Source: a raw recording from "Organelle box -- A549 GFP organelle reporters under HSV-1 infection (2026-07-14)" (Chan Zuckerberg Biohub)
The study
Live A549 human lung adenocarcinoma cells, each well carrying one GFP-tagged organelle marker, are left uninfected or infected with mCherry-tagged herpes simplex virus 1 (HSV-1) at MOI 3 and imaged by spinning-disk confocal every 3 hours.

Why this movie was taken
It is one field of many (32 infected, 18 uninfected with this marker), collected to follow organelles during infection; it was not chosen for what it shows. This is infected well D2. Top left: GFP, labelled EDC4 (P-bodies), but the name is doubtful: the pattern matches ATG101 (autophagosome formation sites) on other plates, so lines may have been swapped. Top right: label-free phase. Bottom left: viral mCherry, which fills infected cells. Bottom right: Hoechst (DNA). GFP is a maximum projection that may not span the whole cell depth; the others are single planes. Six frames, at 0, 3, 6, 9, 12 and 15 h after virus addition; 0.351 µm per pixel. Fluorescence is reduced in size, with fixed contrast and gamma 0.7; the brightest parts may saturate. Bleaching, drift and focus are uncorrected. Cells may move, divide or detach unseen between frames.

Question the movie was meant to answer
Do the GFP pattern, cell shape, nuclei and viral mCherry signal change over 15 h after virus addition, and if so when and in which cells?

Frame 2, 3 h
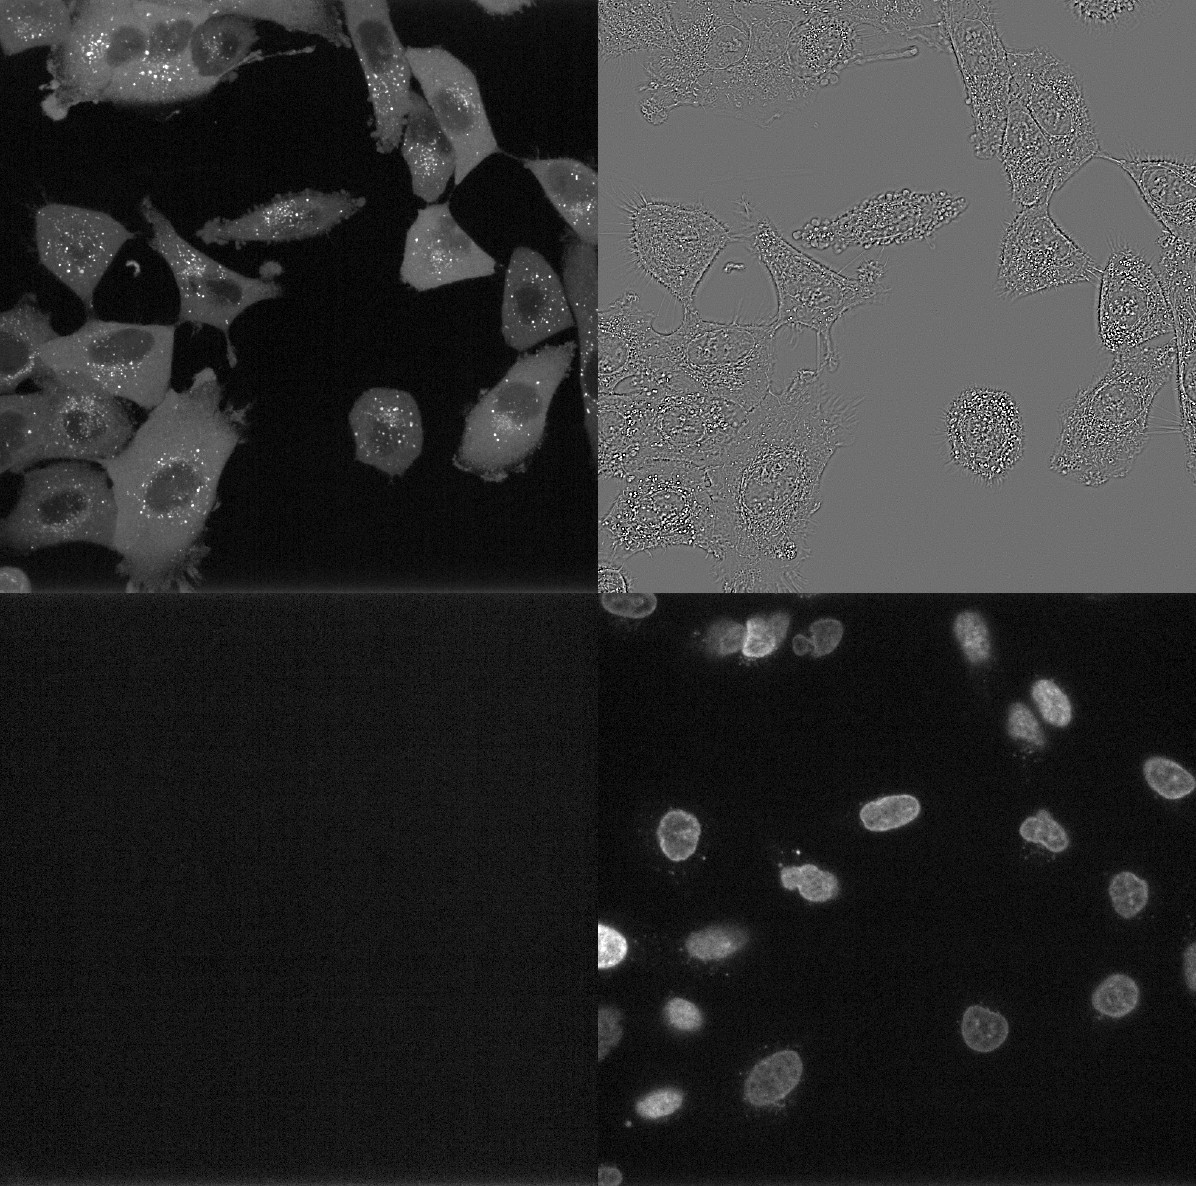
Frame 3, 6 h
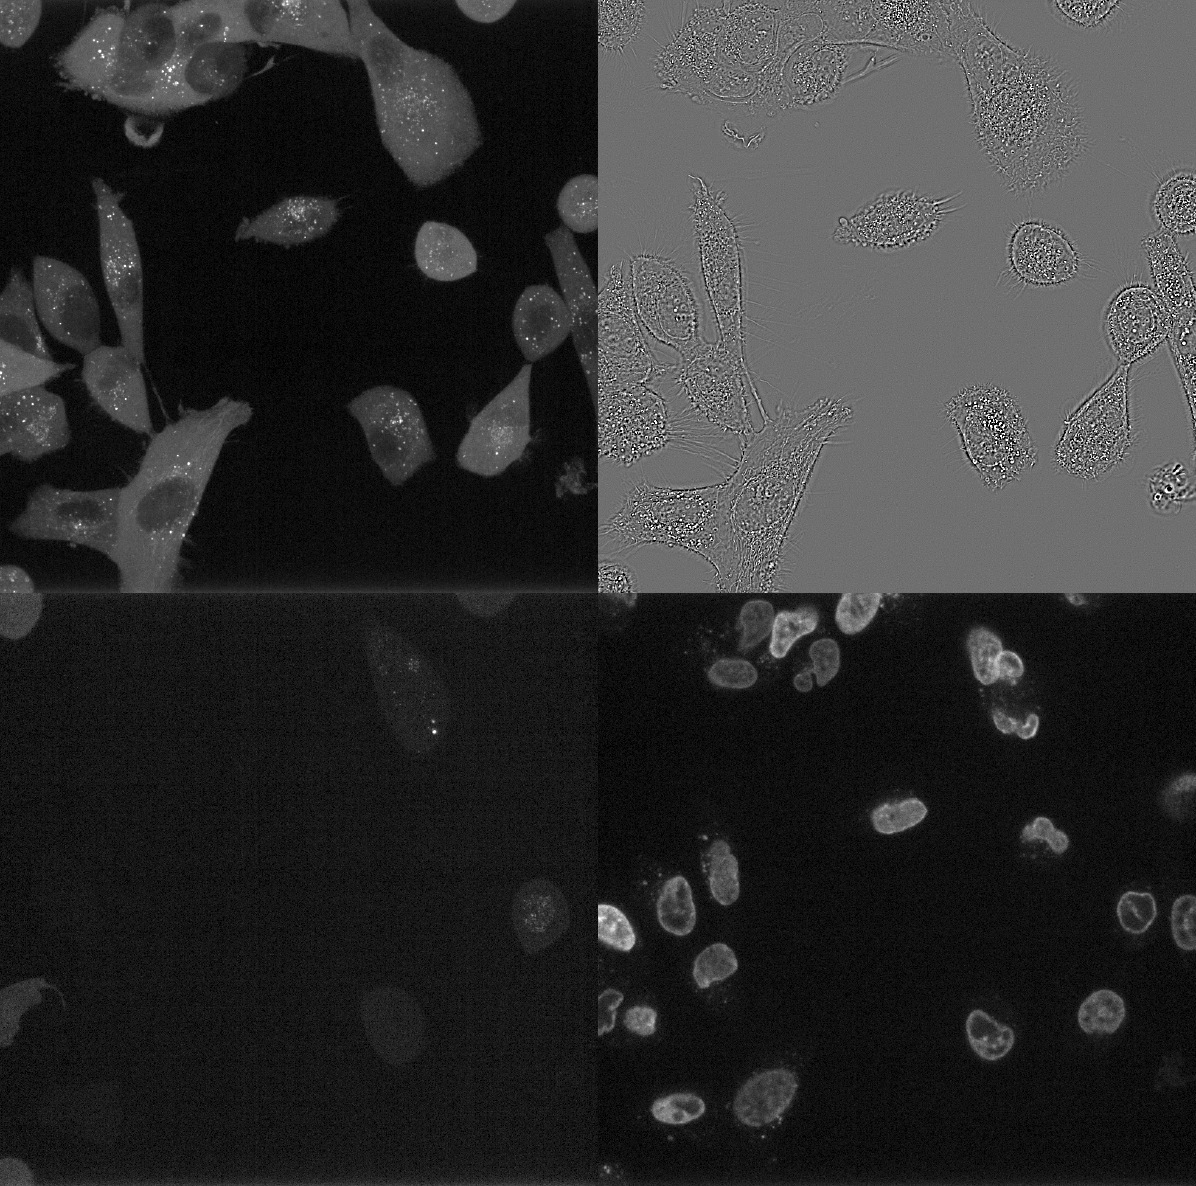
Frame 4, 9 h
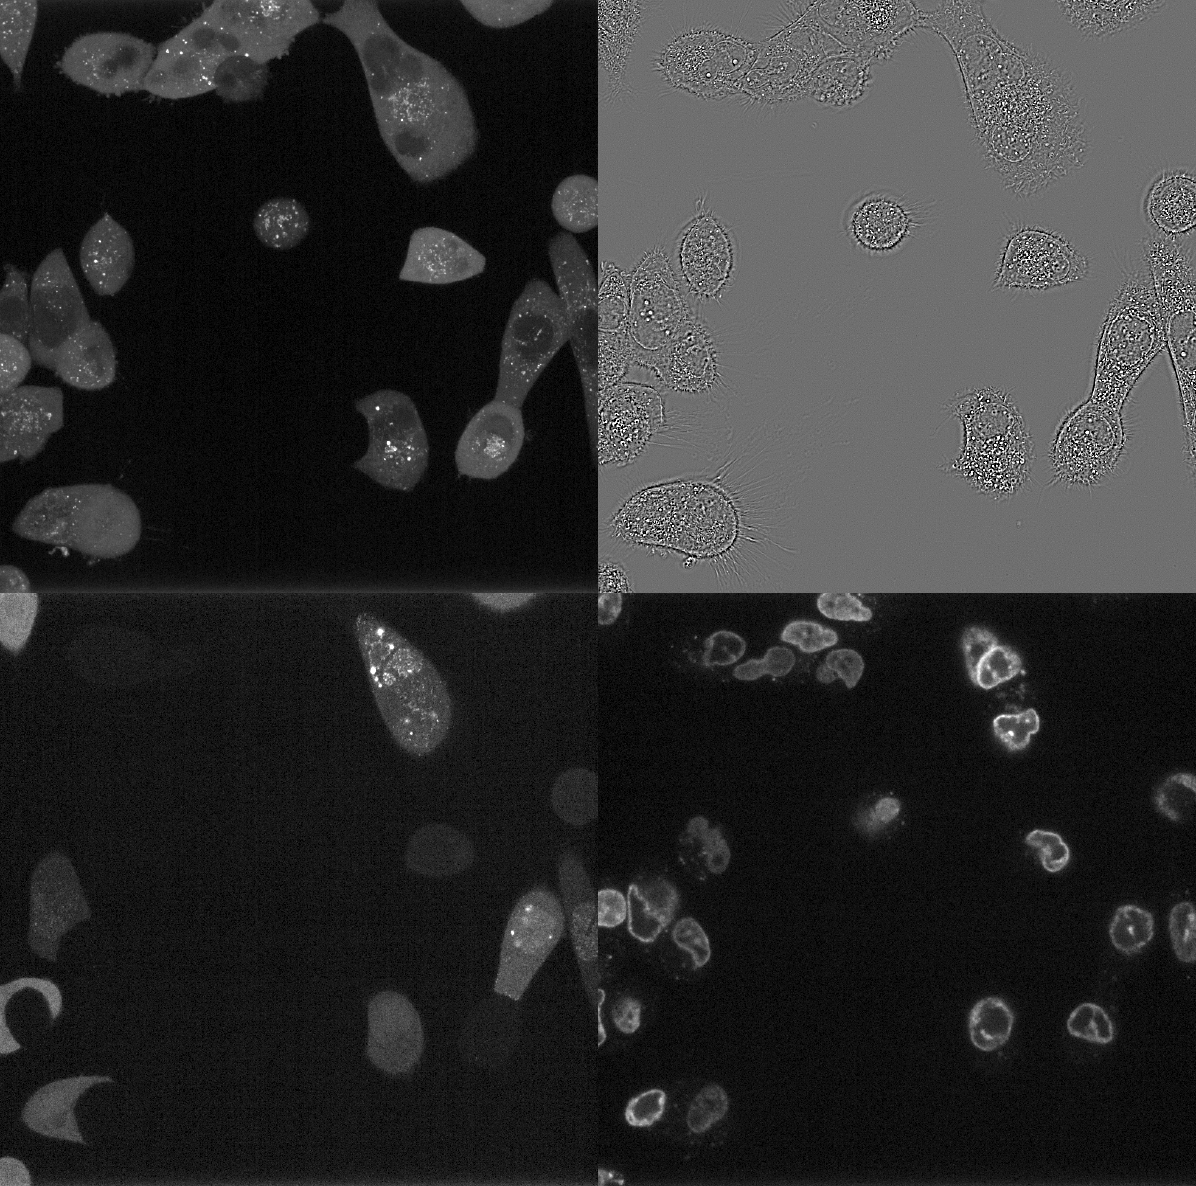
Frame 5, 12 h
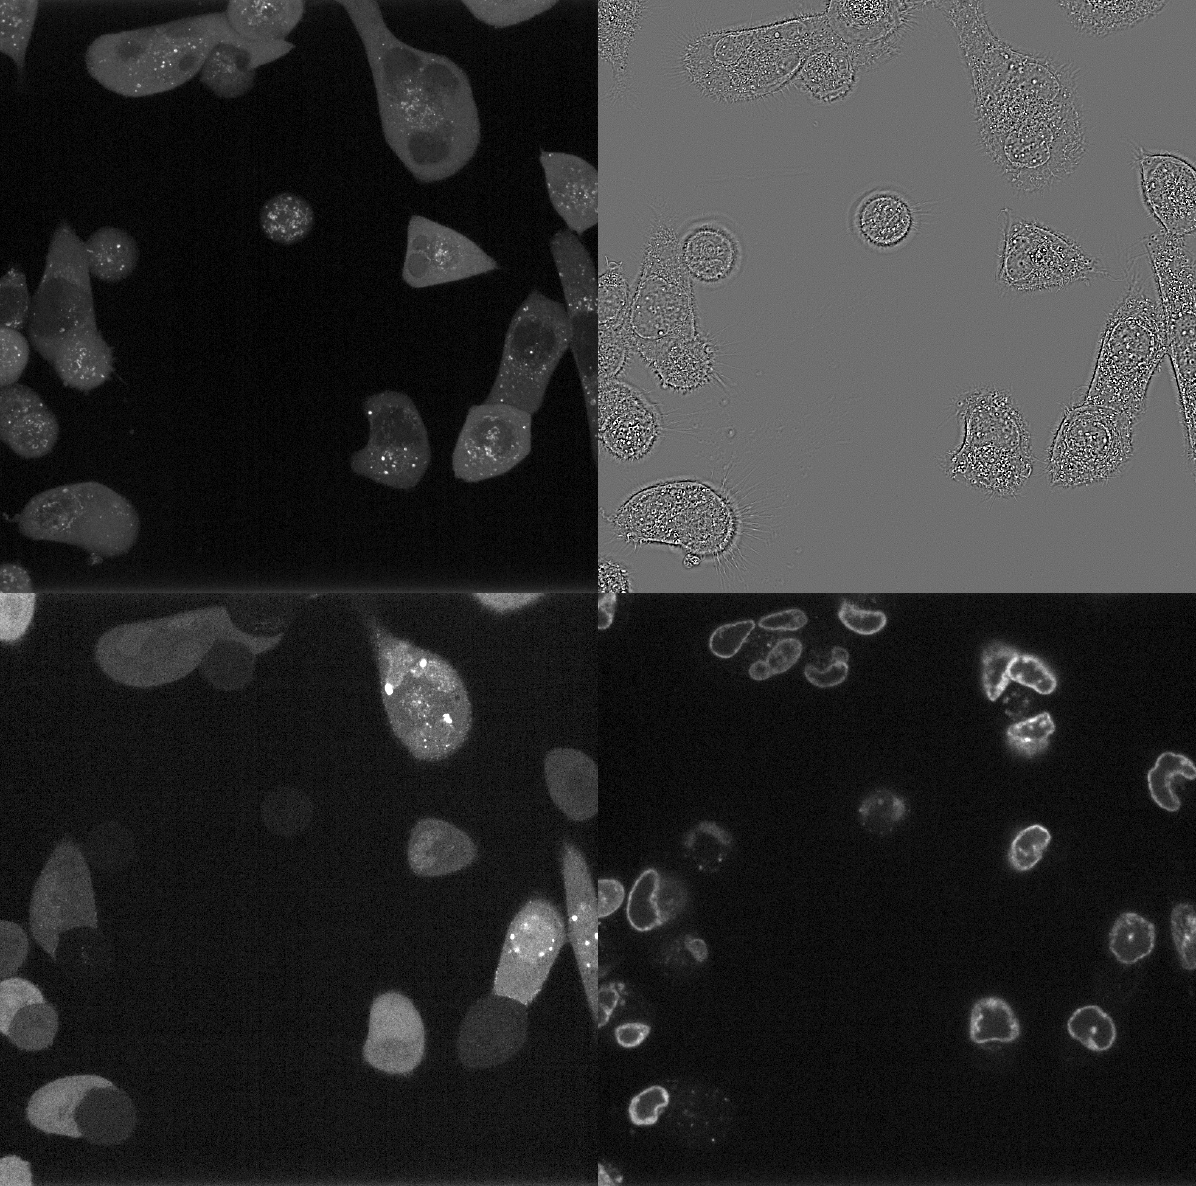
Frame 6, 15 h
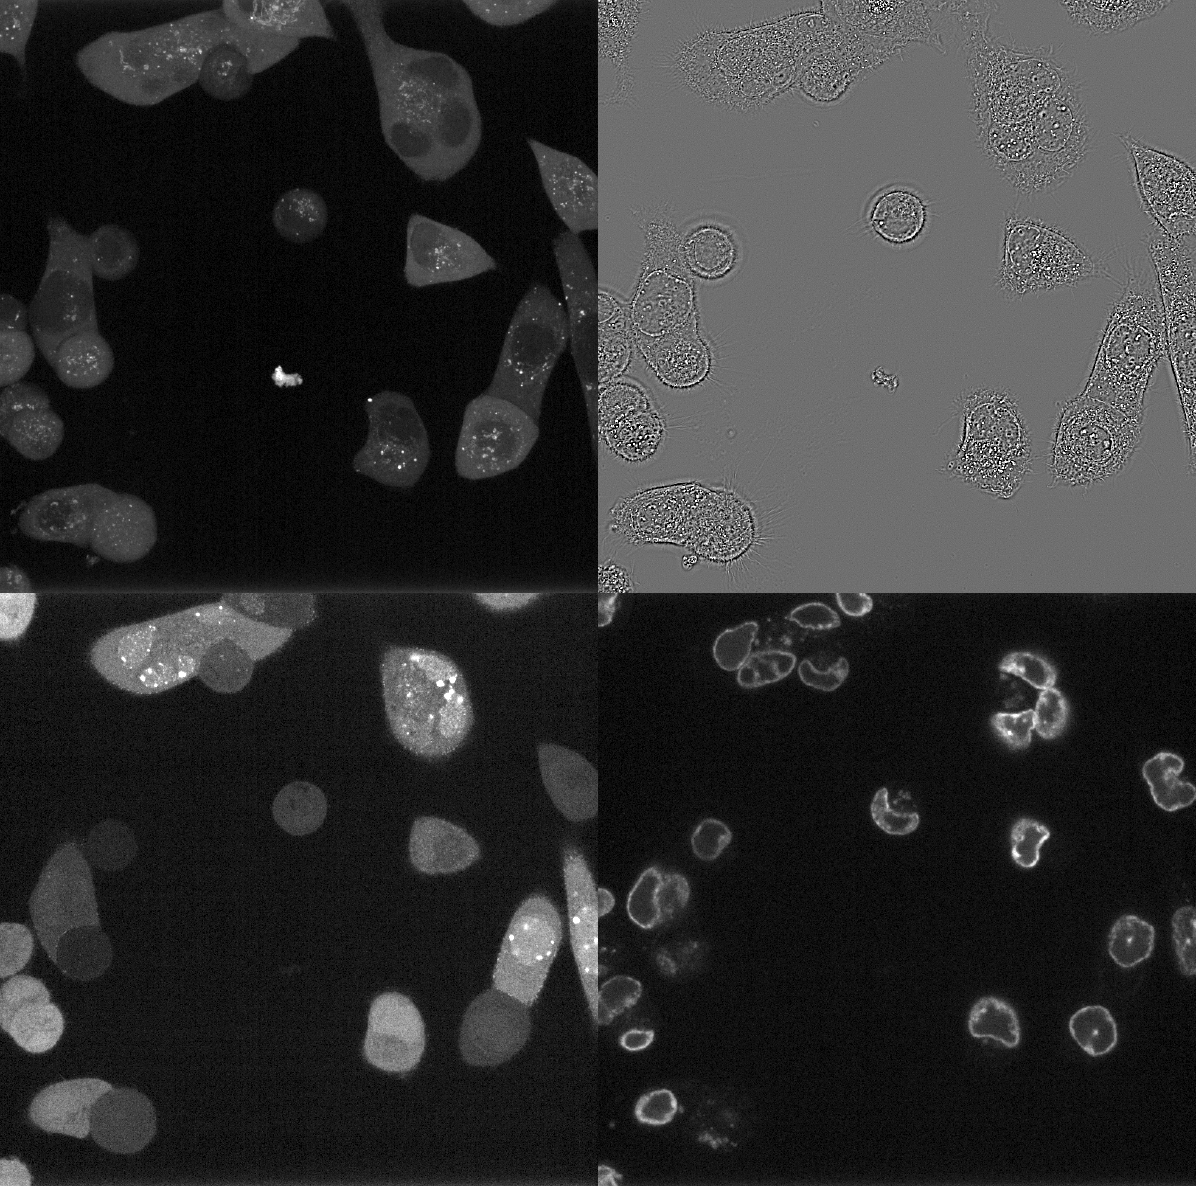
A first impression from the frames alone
Viral mCherry jumps, and foci appear in all three nuclei at once, after the border between two cells disappears. Seen: at 9 h a faintly positive cell meets an even fainter one across a line. At 12 h GFP and mCherry are continuous across the former line and mCherry is still low and even. At 15 h mCherry rises sharply, all three nuclear profiles carry foci and two are grainy. The adjoining round cell stays dim with a sharp border. Known: HSV-1 onset differs widely between cells, and glycoproteins can fuse cells, usually to a limited extent for wild type. Inference: shared cytoplasm may synchronise nuclei, or let one advanced nucleus push the others forward. Overlap, a pre-existing multinucleate cell, or coincident late expression remain possible, because the two GFP levels were already similar.

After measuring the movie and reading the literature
Nuclei in fused infected cells share viral spots
Two herpes-infected lung cells appear to fuse, and viral bright spots then appear in all three of their nuclei within the same 3 h, but whether sharing a cytoplasm caused this was not tested, and an unfused neighbour brightened just as steeply and gained a few spots too.

The claim that matters, that a shared cytoplasm made the nuclei run together, was not tested: it needs 10-15 min frames, a membrane marker and blocked fusion. In the one fusing pair whose order could be seen (field_D_2_8), the donor nucleus had a focus at 9 h and the recipient's foci came at 12 h, before visible mixing. That speaks against synchrony there.

What is seen is narrower. At 9 h a dark seam separates two infected cells, with mCherry +3.5 on the left and about +1 in the right cytoplasm; at 12 h mCherry is level across it and no dip remains. Level brightness alone would not show fusion: two touching cells in field_C_2_12 nearly match, yet a dark line persists between them. The target has no such line. In field_D_2_8 a donor falls from about +57 to +42-50 as the recipient rises from +12-18. HSV-associated fusion is the likely reading in both, though inferred.

Foci then appear in 3 of 3 target nuclei between 12 and 15 h (0, 0, 1, then 4, 5, 4). Dimming the 15 h image to 12 h brightness still leaves detectable foci, so brightness alone does not explain it.

The rise in mCherry is ordinary. The unfused round neighbour rose 4.1-fold over the same 3 h, against 2.5-fold in the target, and gained two or three foci. Nucleus A was already positive at 9 h, so the two cells may simply have been at a similar stage.

I then compared foci at 15 h. Nuclei in one cytoplasm agreed in 8 of 8 pairs, from only 4 cells chosen after their foci had been noticed. Unfused touching pairs were both positive in 4 of 32, and in 4 of the 16 with any foci. This fits a shared state, but does not measure onset, and the selection favours it.

Could the raw data have produced it? GFP is a projection, so overlap could hide or mimic a border; mCherry and Hoechst are single planes, so foci in other planes are missed, and a focus shift could change counts. Level mCherry in a single plane makes simple overlap less likely. Three-hour frames make events hours apart look simultaneous.

The record has no paper and does not identify the tag, so the foci may be capsid sites, aggregates or something else. The nearest opened paper, PMC5671993, reports onset spread of more than 3 h between cells; HSV-1 syncytia and tagged-VP26 nuclear aggregates are known. Only the within-cytoplasm comparison is possibly new.

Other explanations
1. Coincident late expression (about 40% as sufficient cause). For: nucleus A already positive at 9 h; the unfused round neighbour rose 4.1-fold and gained foci in the same interval. Against: only 4 of 16 touching unfused pairs with any foci were both positive; in field_C_2_12 an unfused cell at +125 had 0 foci beside a binucleate cell with 5 and 3. Two cells of like stage would also look concordant.
2. One advanced nucleus pushes the others (about 10%). For: field_D_2_8 donor had a focus at 9 h, recipient none until 12 h. Against: recipient foci came while its cytoplasm was dim and the border present; in the target no nucleus was detectably ahead, though 9 h is too dim to test.
3. Overlap without fusion (about 15%). For: GFP is a projection, cells overlapped at 6 h, and in field_C_2_12 two unfused cells reach about 131 and 138. Against: that pair keeps a dark line at 15 and 18 h; the target has none.
4. Pre-existing multinucleate cell (about 5-10%). For: GFP nearly continuous at 3 and 6 h (a check's session view was); such cells occur in controls. Against: seam and mCherry difference at 9 h.
5. Display, drift or saturation: not supported for the patches measured.

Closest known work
Nearest opened: PMC5671993 (passages): mCherry HSV-1 in Vero cells at MOI 5, onset differing by more than 3 h between cells. Same: live single-cell timing. Differs: the passages returned do not compare nuclei within fused cells.
PMC5962101 (passages): wild-type HSV-1 made syncytia in Vero cells with salubrinal and not without it; a syncytial mutant fuses without it. Differs: counts in fixed cells, not timing among nuclei.
PMC3432071 (passages): fluorescent VP26 can aggregate in nuclei depending on tag, cell type and stage. Differs: the tag here is unknown; fusion was not addressed in the passages read.
PMC9262197 (passages): timestamp HSV-1 separating early and late infection; the passages did not address syncytial nuclei.
PMC4431828 (abstract only, not opened): fusogenic varicella-zoster virus transfers proteins to axons.
Left as new: only the comparison of foci among nuclei of one cytoplasm with unfused neighbours, in 4 selected cells. None of about nine title/abstract searches found it measured, which is weak evidence of absence.

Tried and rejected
Automatic Hoechst segmentation merged the three nuclei; hand-placed ellipses were used, and these may include some cytoplasm. Whole-field spot counts contain about 15-30 false spots per uninfected frame and were not used. The dimming test fails at 9 h. Proportionally dimmer foci in the round cell at 12 h might have been missed, so its onset interval is less certain than the target's. The upper cell of field_C_2_12 first looked fused; a step at 12 h (about 50 to 84) and a dark line at 15 and 18 h rejected that. That only multinucleate cells make foci was rejected: apparently single-nucleus cells also have them (for example main s1, 3 spots).

